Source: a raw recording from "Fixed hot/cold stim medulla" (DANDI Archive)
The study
The authors image live larval zebrafish by two-photon microscopy while the water flowing past them is warmed and cooled, to ask how neurons of the medulla represent hot and cold stimuli.

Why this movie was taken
It is one of many optical planes recorded one after another, each during its own run of a similar sequence; it was not chosen for what it shows. The larva is 5 days old, nac -/-, Elavl3-H2B:GCaMP6s. The indicator is in neuronal nuclei: each small spot is a nucleus, brighter when its neuron is active. One grey panel, a single plane aimed at the medulla (hindbrain), possibly including neighbouring regions; 0.893 µm per pixel. 171 frames, each a 6.3 s average, cover 0-1068 s, so brief events are blurred. Approximate temperatures: 24.6 °C to 37 s; 20.4 at 86 s; 23.6 at 111 s; 28.0 at 169 s; about 31 from 223 to 313 s; 20.4 at 421 s; 18.9 at 503 s; 23.9 at 554 s; about 30.4 from 674 to 764 s; 25.5 at 824 s; 19.7 at 937 s; 26.5 at 1018 s; 26.8 at the end. Contrast is fixed; motion and bleaching are uncorrected, speckle is photon noise, and focus can drift slightly.

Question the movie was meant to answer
Does the brightness of nuclei in this plane change with water temperature, and if so where and when?

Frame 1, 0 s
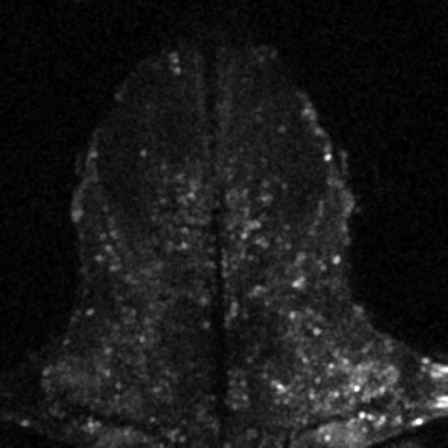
The larva's hindbrain is at rest near 24.6 °C, before the water is cooled and then warmed. The plane is aimed at the medulla, whose two halves flank a midline nearly free of labelled nuclei. Paired dark zones toward the tapering end are probably neuropil, where axons and dendrites meet away from cell bodies; the nuclei crowded into the flared end may belong to a neighbouring region, possibly cerebellum.

In other larval zebrafish work, trigeminal neurons innervating the head skin detect temperature and send it into the hindbrain, where some neurons follow temperature itself and others its rise or fall; these signals help select swims and turns. When a neuron fires, calcium reaches its nucleus and H2B:GCaMP6s brightens, fading over seconds, so this recording follows sustained activity, not single spikes.

Most nuclei are dim, while scattered ones are bright beside the midline and more laterally. One frame cannot separate ongoing firing from high indicator expression. The flared end is brighter on one side, which could reflect a tilted plane as easily as lopsided activity. The streaks beside it do not look nuclear and may be non-neuronal tissue. The test is whether particular nuclei change with the coming cooling and warming, and whether they repeat in the second cycle.

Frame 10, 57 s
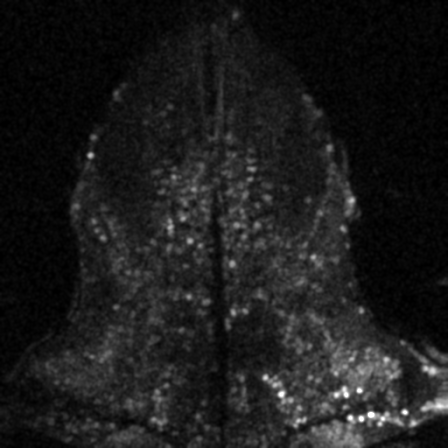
Cooling has only just begun, with the water near 23 °C, and most hindbrain neurons show no clear change. The best candidates for a response are a short row of neurons on the medial side of the brighter flared region. Their nuclei are dim at 13-19 s, start brightening by 25 s and are strongest at 50-57 s. A fainter group near the matching place across the midline also becomes clearer. Because the rise starts before the nominal cooling at 37 s, it could be spontaneous activity that cooling then sustained, or a slight drift in focus. A neighbouring lateral cluster is already very bright at 13 s, dips, then recovers, so it fluctuates without any change in temperature.

Correction: the imaged depth shifted between 0 and 13 s, changing the tissue outline and which nuclei appear, so 13-25 s is the better baseline. The flared region's side-to-side difference persists, which favours tilt or expression over a passing burst of activity.

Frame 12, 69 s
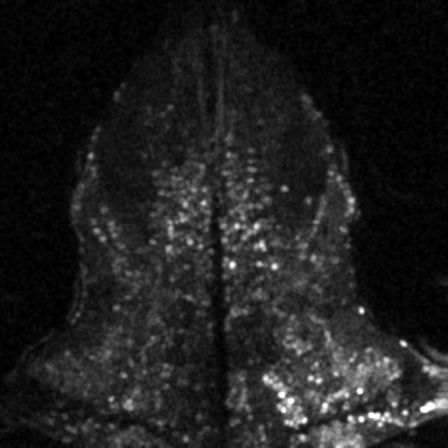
As the water cools toward about 22 °C, neurons across the flared region become more active, most strongly on its brighter side, and many medullary neurons join them. By 69 s the mean signal of that side is about 1.35 times its level before cooling, against about 1.2 times on the opposite side. The medial row stays bright and extends rather than fading, so its earlier rise looks sustained, and a pair of neurons lateral to it appears by 63 s and persists. In the medulla, a neuron beside the midline brightens by 63 s and stays bright at 69 s.

Such breadth would suit shared cold input or a change in arousal or motor drive. Some edge nuclei change at 69 s and a few medullary nuclei appear only then, so a small depth change or a brief burst probably adds to the count. However, the tissue outline barely moves between 57 and 69 s, so depth alone is unlikely to explain a rise on both sides. Cold is a plausible cause, but one cooling cannot exclude a spontaneous rise.

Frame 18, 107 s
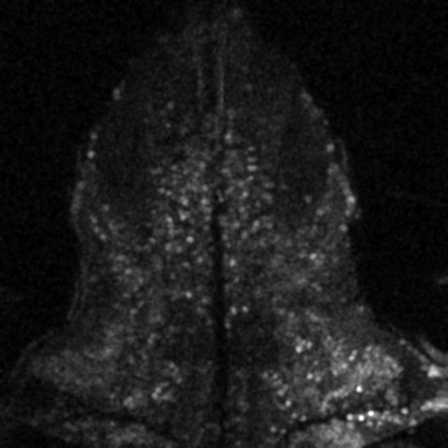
The flared region's broad cold-phase activity peaks at 75-82 s, then falls as the water passes its coldest point, near 86 s, and begins to rewarm. Its brighter side reaches about 1.4 times the level before cooling, drops by 88 s and is back near its start by 107 s; the opposite side falls with it. The medial row follows the same course, bright through 82 s, weaker by 88 s and barely distinguishable at 107 s. Nuclei along the nearby tissue edge stay in place through 88 s, so the first drop is probably less firing, not drift. Because the water is then still almost at its coldest, these neurons may follow cooling, or adapt, more than report cold itself, though 6.3 s averages and approximate temperatures leave this open.

Other neurons differ in timing: a cluster between the row and the medulla brightens by 75 s and peaks around 82-88 s, while the pair lateral to the row stays bright through 94-101 s. The midline medullary neuron is still strong at 94 s, then dims.

By 107 s edge nuclei and the midline gap have changed, so depth may add to the last part of the decline, but most of the fall came earlier.

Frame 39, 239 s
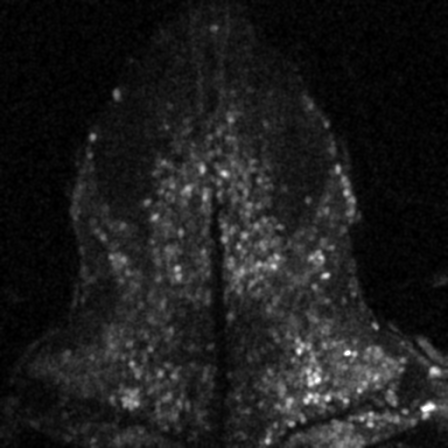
Warming recruits small, separate groups of neurons in sequence rather than the whole hindbrain. Medullary neurons beside the midline mostly dim from 126 s to 214 s. Meanwhile a lateral medullary group of about four nuclei brightens steadily from about 176 s, near 28 °C, to 239 s, near 31 °C, keeping its arrangement; this smooth climb makes it the clearest heat candidate. On the flared region's brighter side, a lateral pair switches on at 182-188 s, as the water reaches about 28 °C, and is still bright at 239 s. The compact group facing the medulla, largely quiet from 157 to 207 s, returns at 214 s, near 30 °C. On the opposite side, a cluster active from 126 s to 182 s, with a gap at 157-163 s, is nearly gone by 214 s, so heat does not drive all neurons alike.

At 220 s, as the water nears 31 °C, many medullary nuclei brighten suddenly, including a short row in the half beside the brighter flared side, and that half strengthens further by 239 s. Heat or a turning-related state could recruit them. Other nuclei are replaced at the same step, so a depth shift probably contributes, but the lateral group and pair began before it.

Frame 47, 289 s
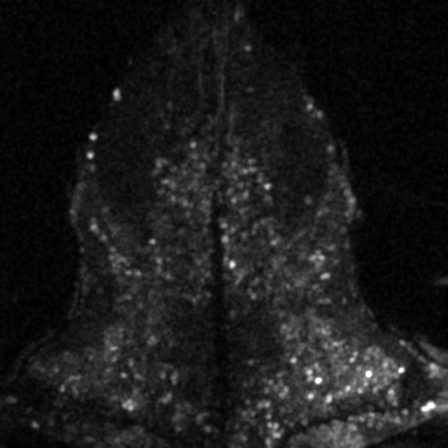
Hindbrain activity is not simply held up by steady heat: the water stays near 31 °C, yet active groups drop out one after another. The one-sided medullary brightening strengthens to about 257-264 s, dips at 270 s, recovers at 276 s and is largely gone by 283 s. The compact flared group beside it follows the same course and is lost by 289 s, while the medial row is also bright at 251-276 s, so that row can be active without any fall in temperature. The lateral flared pair fades at 264-270 s. Adaptation to maintained warmth, or the end of a motor or arousal state, could explain these losses. In other larvae the anterior hindbrain turning region switches sides faster as the water warms [PMC10171858], so a one-sided state of almost a minute would be unusually long for that circuit. Edge nuclei also change at 270-289 s, so depth probably adds to some drops.

The lateral medullary group keeps its arrangement and stays near its peak through 283 s, then weakens by 289 s although the water is still hot, which suggests slower adaptation. One midline neuron is bright at 270 s, dim at 283 s and bright again at 289 s, probably fluctuating independently of temperature, although small depth changes remain possible.

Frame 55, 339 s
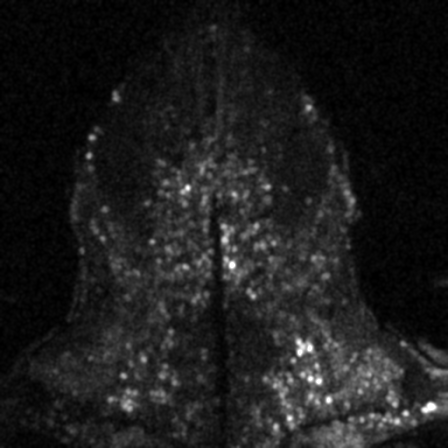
Around the end of the warm plateau, activity in the brighter flared region moves from lateral to medial neurons. Several bright lateral nuclei fade between 295 and 320 s, while a compact group facing the medulla and the medial row are already bright by 302 s, before the nominal cooling at 313 s. The row dips at 314 s but stays visible, and the compact group is strongest at 339 s, when the water is still near 30 °C. The row seems to be in the same place as the first cooling's candidate, but it was also bright at 251-276 s in steady heat, so its return does not favour a response to falling temperature. The compact group was likewise active earlier in this plateau, and recurring heat-driven or motor activity fits both better.

In the medulla, neurons beside the midline on that side brighten by 320 s and remain bright, while a lateral pair, clear at 314 s, dims by 333 s. Edge nuclei largely hold their places through 333 s, so drift alone is an unlikely cause. The broader brightening at 339 s, including the opposite half, coincides with changed nuclei at the edge and tapering end, so part of it is probably a depth shift.

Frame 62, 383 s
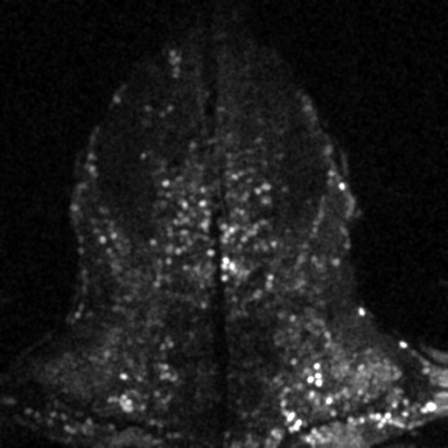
As the water cools from about 30 to 25 °C, the brighter flared region does not respond as one unit. The compact group facing the medulla is still strong at 346 s but almost gone at 352 s, near 28-29 °C, and much of the medial row fades with it. This group also appeared near 30 °C during the warming, so loss of heat drive is a reasonable explanation. Nuclear GCaMP6s usually fades over several seconds, so a change in depth probably contributes. A tight cluster just lateral stays bright, with another nucleus joining by 371 s, and a cluster across the midline also persists.

Some medullary neurons become or stay active as the cooling proceeds. One neuron beside the midline stays bright throughout, while its immediate neighbour brightens from 364 s and rivals it by 383 s; a neuron across the midline also strengthens and persists. Falling temperature or ongoing motor drive could explain this. However, new nuclei appear along the tissue edge from 364 s and near the tapering end from 377 s, and the outline changes with them, so the sharper, more numerous medullary nuclei are not clear recruitment.

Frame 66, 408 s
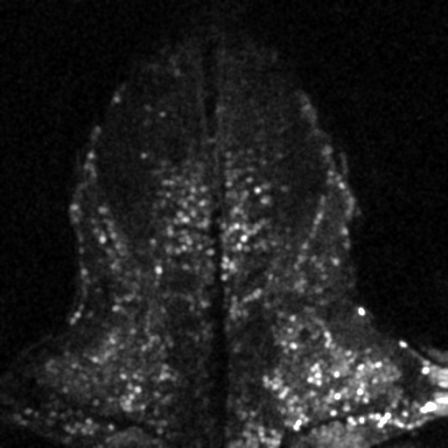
As the water cools from about 25 to 22 °C, neurons throughout the flared region become more active, on both sides. Little changes until 396 s, near 23 °C, when the medial part of the brighter side begins to brighten. By 402 s many nuclei stand out there, including the group facing the medulla and the medial row, and lateral ones strengthen further by 408 s. The opposite side is dimmer but rises by a similar proportion, about a fifth between 389 and 408 s. A broad rise also appeared near 22 °C in the first cooling, which favours cold drive or cold-evoked arousal. The tissue outline had already shifted by 371 s and then holds roughly steady through this rise, so although a few tapering-end and edge nuclei change, depth alone is unlikely to produce it.

The changes are not uniform: the midline medullary neurons weaken after 396 s, while a nearby medullary pair brightens and the tight lateral cluster changes little. The midline neurons are therefore weaker candidates for tracking sustained cold than I suggested.

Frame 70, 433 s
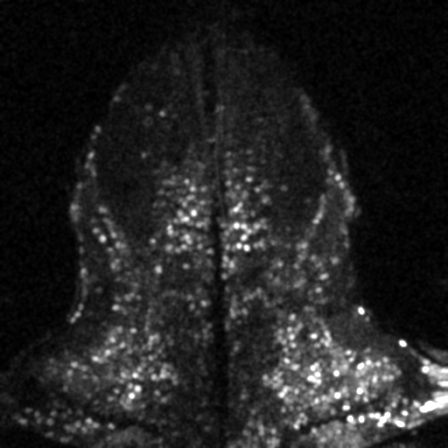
Flared-region activity climbs to its strongest as the water nears 20 °C, and it does so on both sides. By 421-433 s the mean signal is roughly 1.45 times its level before the broad rise on the brighter side and about 1.6 times on the other, where many more neurons are now bright. The peak comes as cooling slows, not at the lowest temperature, so the neurons may respond to the cooling as well as to the cold; arousal could also spread so widely. Edge nuclei change from 421 s, but the tissue outline does not shift with this gain. The group facing the medulla dims at 415 s and is back at 421 s, so it fluctuates within the general rise.

In the medulla, a small cluster beside the midline brightens sharply at 415 s, together with a neuron just across it, then falls back by 421 s to about its earlier level. Edge nuclei barely change at the rise, so this is probably a shared burst, perhaps linked to movement, rather than a temperature readout. Two neighbouring neurons nearer the tapering end on the same side stand out from 421 s and stay bright at 433 s, making them possible cold candidates. A lateral neuron, strong through 427 s, has dimmed by 433 s while the water is still cold.

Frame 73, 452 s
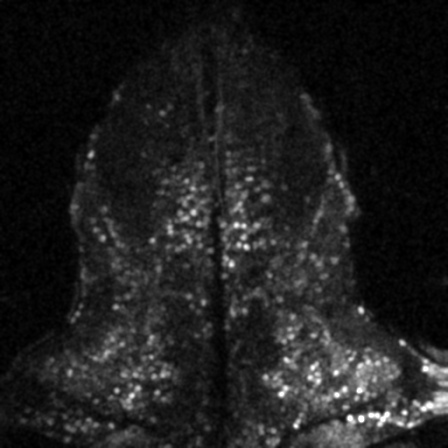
Cold-phase activity in the flared region begins to fade while the water is still near 20 °C and cooling slowly. Both sides peak again at 440 s, then lose about a fifth of their signal by 452 s, with many of the same nuclei dimming in place. Adaptation, or a response tied to cooling rather than to cold itself, would explain a decline without rewarming. Edge and lateral nuclei also change at 452 s and the tapering-end outline starts to extend, so a depth shift probably adds to it. The compact group facing the medulla strengthens at 440-446 s and drops at 452 s with the rest, whereas the tight cluster just behind it remains distinct.

In the medulla, a pair of bright neurons beside the midline holds through 446 s, then weakens. Just behind it, on the flared-region side, a small cluster brightens at 440 s, dims at 446 s, and one member is bright again at 452 s. Such switching in steady cold suggests activity unrelated to temperature, although small depth changes remain possible.

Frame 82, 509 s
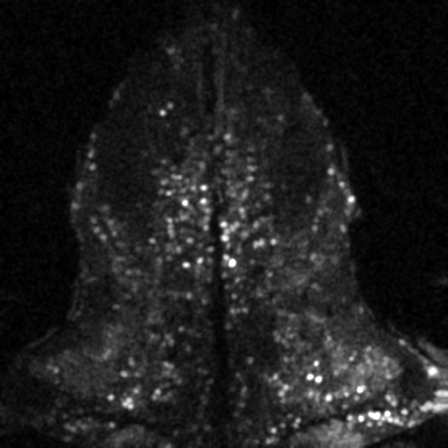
As the water reaches its coldest, near 19 °C, a few medullary neurons stay active while much of the flared region quietens. The medullary neuron beside the midline that was flickering is strongly bright by 465 s and stays so through 509 s, so I was too quick to call its activity unrelated to temperature. Two neurons across the midline emerge by 477 s and persist from 490 s, making them further candidates for sustained cold drive, though ongoing motor activity could also hold them up.

In the brighter flared region, the compact group facing the medulla fades gradually, whereas a pair just lateral strengthens. Different adaptation to cold could produce this split, but nearby edge nuclei fade and others at the tapering end emerge, so slow drift in depth probably contributes.

By 509 s, several neurons near the midline brighten in both halves. Rewarming is only just starting and edge nuclei change too, so this is not yet a warming response.

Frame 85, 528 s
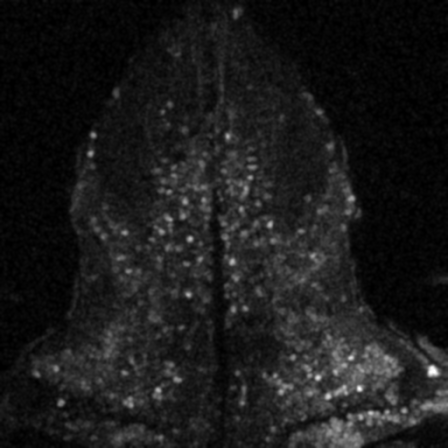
As rewarming takes the water from about 19 to 21 °C, the medullary neurons that were most active in the cold lose much of their signal. The neuron beside the midline and its bright neighbours in both halves hold steady at 515 s, then dim together at 521 s while keeping their arrangement, and the midline neuron is weaker still at 528 s. Withdrawal of cold drive could explain this, since nuclear calcium falls over seconds once firing drops, as could the end of a shared motor or arousal state.

The case is not clean. Several edge nuclei and the bright row bordering the flared region also dim at 521 s, and by 528 s some edge nuclei are replaced and others appear beside the midline, so a depth shift probably removes part of the signal. In the brighter flared region, lateral neurons strengthen at 521 s as the bright pair weakens, so the loss is not uniform. This makes them possible warming candidates, though the same shift could bring them into focus.

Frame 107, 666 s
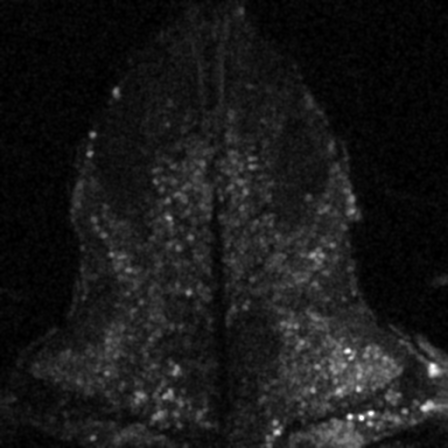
As the water warms from about 21 to 29 °C, the hindbrain is mostly quiet, interrupted by brief shared bursts. At 572 s, near 24 °C, many medullary nuclei in both halves brighten sharply, with four nuclei in the brighter flared region, some across the midline and others at the tapering end. Nearly all are dark at 578 s, the same set is bright again at 584 s, and weaker versions recur to about 628 s. Repeated lighting of the same nuclei for one or two averages suggests a shared motor or arousal event. A movement that carries tissue through the plane would look similar, and edge nuclei do change with the bursts.

Between bursts the medulla dims gradually and is weak at 666 s, as it was during the first warming. One medullary neuron is an exception, bright from 534 s to 572 s while its neighbours dim. The flared cluster across the midline fluctuates, weak at 622-641 s and back by 647 s.

By 653-666 s, as the water passes 27-29 °C, the lateral medullary group starts to brighten and a lateral pair in the brighter flared region strengthens. Both also brightened in the first warming, which makes them the better heat candidates.

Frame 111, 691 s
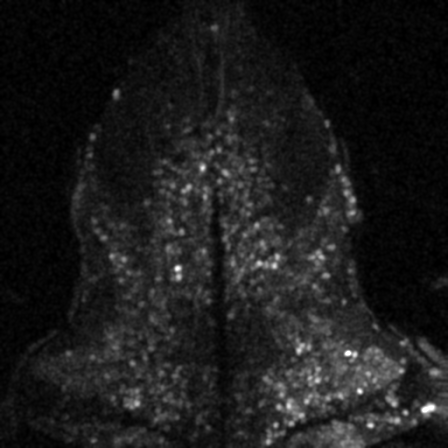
As the water levels off near 30 °C, the small groups recruited by the first warming become active again. The lateral flared pair jumps in brightness at 672 s and stays strong, and the lateral medullary group keeps climbing smoothly to 691 s. A short row of about three medullary nuclei emerges at 678 s and is brighter by 691 s; it lies where a similar row lit up at 220 s, on arrival at the first warm plateau. Medial flared neurons begin brightening at 672 s and the compact group facing the medulla is clear by 691 s. Recurrence of these groups near 28-31 °C in two warmings favours heat drive or a heat-evoked motor state over spontaneous activity. Depth also seems to follow a similar path in both warmings, so it could help reveal the row, but the lateral group's gradual rise is hard to explain by focus.

By contrast, many neurons in both medullary halves brighten only at 691 s, including a striking pair across the midline. Edge and tapering-end nuclei change with them, so a depth shift probably contributes. The opposite flared cluster fades from 672 s while one just lateral to it appears.

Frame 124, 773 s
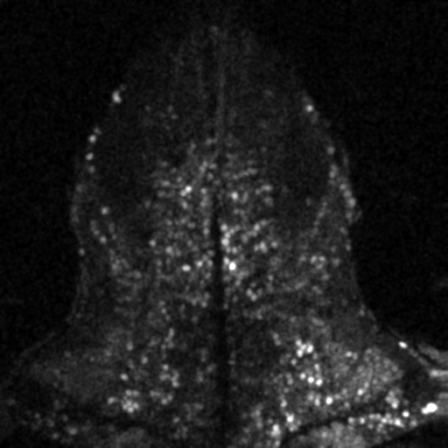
During steady heat near 30 °C, flared-region neurons on the brighter side switch on and off rather than holding a constant response. The compact group facing the medulla and many medial neurons weaken at 704 s, are strong at 722-729 s, fade by 748 s and return at 754-760 s; the compact group is stronger still at 773 s, as cooling begins. The short medullary row and much of that medullary half drop out at 704 and 748 s with them and return by 710 s after the first gap, so a shared motor state, or a brief jump in depth, probably sets these gaps. The compact group also rose late in the first plateau, making cooling an unlikely trigger.

The lateral flared pair stays strong through 722 s and fades by 729 s, recovering only partly at 754-766 s. It also faded during the first plateau, so its heat response is probably transient. The lateral medullary group peaks around 710 s, holds through 748 s, then dims from 754 s, slightly before the water cools, again suggesting partial adaptation.

In the medulla on that side, a midline neuron is clear by 748 s and strengthens through 773 s, possibly driven by prolonged heat. Its rise precedes cooling, although edge nuclei change from 760 s.

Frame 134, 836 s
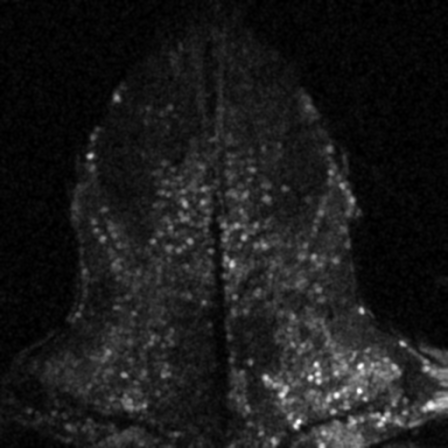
As the water cools from about 30 to 25 °C, the brighter flared region swaps active neurons. The compact group facing the medulla, strong at 773 s, is gone by 785 s, near 29 °C, while the small cluster just behind it stays bright through 823 s. The group was also lost near 28-29 °C in the second cooling, so heat probably helps sustain it, although focus may contribute. The lateral medullary group continues to dim and is at its low level by 804-823 s, as expected if heat drives it. The medial row is bright at 798-804 s, weakens at 817 s and is bright again at 836 s. It was equally bright at 754-760 s in steady heat, so it is not a reliable sign of falling temperature.

In the medulla, the midline neuron stays strong through 792 s, weakens by 817 s, rebounds at 823 s and is dim by 836 s. Fading heat drive could explain its decline. The rebound comes with a brief brightening across both halves and new tapering-end nuclei, so either a shared burst or tissue moving through the plane could cause it; the broad dimming at 836 s cannot be read as silencing alone.

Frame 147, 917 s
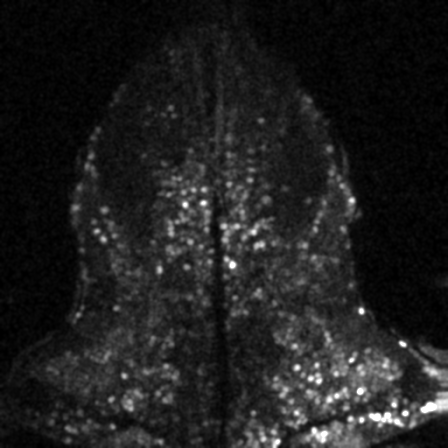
Hindbrain neurons are quiet while the water lingers near 25-24 °C, then many become active as it cools below about 23 °C. From 848 to 879 s temperature barely falls and medullary nuclei are dim; renewed cooling starts only near 879 s, and the rise follows it by about 20 s. The flared region's brighter side gains from 898 s, the medulla from 905-911 s, and the flared region's other side by 911-917 s. By 917 s, near 21 °C, many nuclei are bright in both medullary halves, including the neuron beside the midline and two across it, near the places of the second-cycle cold candidates.

Broad rises begin near 22-23 °C in all three coolings, which favours drive by cold, or by cooling through that range, possibly with arousal. A few edge nuclei change and a tapering-end nucleus appears by 917 s, but the tissue outline is nearly unchanged from 892 to 917 s, so depth contributes little to this rise.

The medial flared row weakens at 848 s, returns by 861 s and is hard to distinguish among other bright nuclei by 917 s. This unsteadiness makes it a weaker falling-temperature candidate.

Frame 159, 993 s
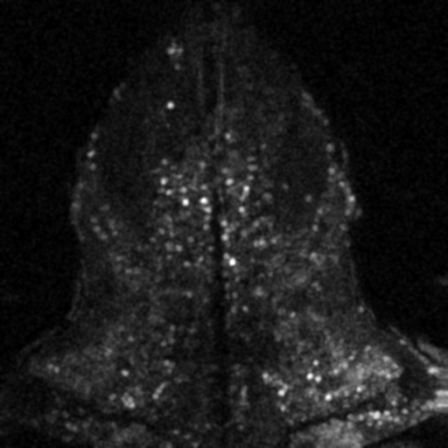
Flared-region activity peaks as the water reaches about 20 °C, then fades slowly while the water is still held near 19 °C. Both sides are strongest at about 923-942 s, and the brighter side has lost roughly a sixth of that signal by 973 s, before any real rewarming. As in the second cooling, the response wanes in maintained cold, which suggests adaptation or sensitivity to cooling itself. It falls faster from 980 s, as rewarming begins, and is near baseline at 993 s, near 21 °C. Border nuclei fade and tapering-end nuclei brighten over that last part, so depth also contributes there. A tight medial cluster of about four is bright at 955 s, drops by 967 s, and two members persist at 993 s.

Medullary neurons are strong too, but fluctuate together: the neuron beside the midline, the two across it and tapering-end nuclei tend to brighten at about 942, 955, 973 and 986 s and dim between. Shared motor or arousal bursts could produce this, as could small repeated depth changes. These neurons remain bright at 993 s, when the water has only started to warm.

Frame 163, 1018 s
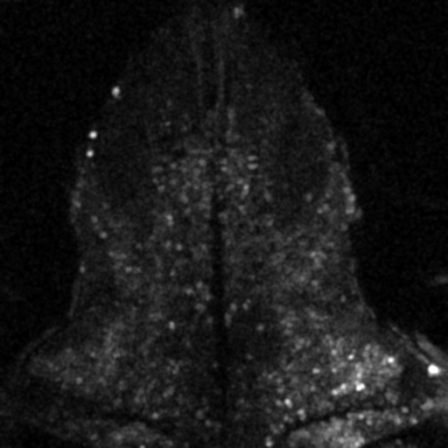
As the water warms quickly from about 21 to 26.5 °C, medullary activity changes neuron by neuron before most of it disappears at 1011 s, near 25 °C. The neuron beside the midline weakens by 999 s, while a faint pair across from it, nearer the flared region, brightens in place and then dims by 1005 s. Tapering-end nuclei persist through these changes, so brief firing, perhaps in a motor state, is plausible. The two cold candidates across the midline stay bright through 1005 s, near 24 °C, so they outlast the coldest water by some seconds.

At 1011 s both halves dim, but tapering-end nuclei vanish and several edge nuclei brighten, so a depth shift probably explains much of the loss. Withdrawal of cold drive could contribute but cannot be separated from it. One neuron nearer the tapering end stays bright at 1011 s, then fades by 1018 s.

In the brighter flared region, the medial row is lost by 999 s, before that shift, while a nearby pair lasts through 1005 s. Lateral neurons stand out from 1011 s, but these warming candidates emerge with the shift.

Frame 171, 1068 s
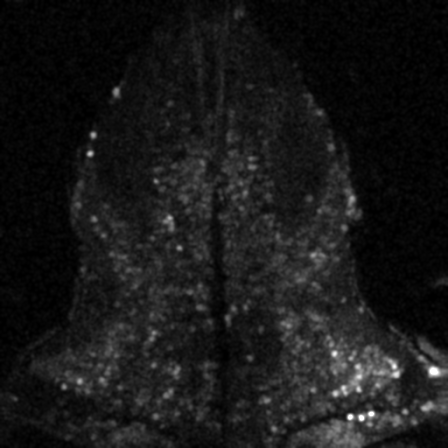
With the water near 26.8 °C, dipping to about 25.5 °C around 1057 s and returning, flared-region neurons on the brighter side keep trading activity. The lateral neuron strong at 1018 s dims by 1024 s. A close neighbour at the region's lateral border lights up at 1037 s and stays bright, joined by another from 1049 s. The brightest neurons of the medial row fade by 1037 s, and several dimmer ones remain. Three neurons in a row beyond the dark boundary brighten by 1043 s and persist.

The main edge nuclei stay in place, so this turnover is probably mostly changing activity, although fainter border nuclei still vary with focus. The border neurons switch on before the dip and stay on after it, so spontaneous or motor-linked firing fits better than a readout of temperature. This weakens the warming interpretation of the lateral neurons at 1011-1018 s.

In the medulla, a small cluster in one half strengthens by 1037-1043 s and lasts, while a neuron near it peaks around 1049-1062 s and dims by 1068 s. There is no broad medullary recovery, as expected if that needs colder water, but the run ends before a plateau could be tested.

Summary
Temperature signals from skin sensory neurons are known to reach hindbrain circuits that shape swimming. Nuclear GCaMP6s reports these neurons' sustained activity here. The clearest response is to cooling: in all three coolings, flared-region neurons on both sides became more active as the water fell below about 23 °C, peaking near 75-82, 421-440 and 923-942 s at about 1.3-1.7 times their earlier level. The response faded from 452 s and from about 948 s while the water stayed cold, so it adapts or depends on cooling as well as cold. Many medullary neurons beside the midline joined, but less steadily. Heat recruited small groups instead. A lateral medullary group rose gradually above about 27-28 °C in both warmings; a lateral flared pair switched on near 28-30 °C and faded during each plateau; a compact flared group was active, with gaps, near 30-31 °C and lost near 28-29 °C on cooling, but also fired in the first cold phase. Brief shared bursts (572, 584 s) and spontaneous turnover (1024-1068 s) show that motor or arousal state probably adds to temperature drive, but behaviour was not recorded. Depth drifts with the stimulus, so single nuclei that appear or vanish are often uncertain.

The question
Yes, for groups of neurons. Cold-phase brightening spans the flared region, possibly cerebellum, on both sides and, less cleanly, the medulla, in all three coolings. Depth alone does not explain it: the tissue outline is nearly unchanged through the third rise, frames with similar outlines in warmer water are dimmer, and a neighbouring plane of this larva and planes from two other larvae brighten in the same three periods. The lateral medullary group is the best heat responder, repeating in both warmings and in the neighbouring plane. For most other nuclei, including the medullary neuron beside the midline, visibility also varies with depth, so no single neuron is a proven temperature reporter. Motion correction and more repeats are needed.

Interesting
1. The flared region's cold response wanes in maintained cold. It could encode cooling below a threshold, or cold with adaptation; arousal is a third possibility. In another larval circuit, the anterior hindbrain turning region, mean activity is also higher in colder water [PMC10171858]. Confidence in the response is high, in the mechanism low. Varying cooling rate and endpoint, with long holds and tail recording, would separate these.

2. Heat recruits a few groups with different time courses: a gradual lateral medullary group, a transient lateral pair and an intermittent compact group. Together they could signal both warmth and its onset. Confidence is moderate for the lateral group and low to moderate for the others, because depth follows a similar path in both warmings. Volumetric imaging with a calcium-insensitive nuclear marker would test this.

3. In another plane of this larva, the second cooling made nearly all hindbrain nuclei flare several-fold within seconds near 20.5 °C and fade over about a minute, while this plane showed only a graded rise. The cold response may sometimes tip into a network-wide event. Confidence is low, with one example. Simultaneous multi-plane imaging over repeated coolings would show how often this happens.

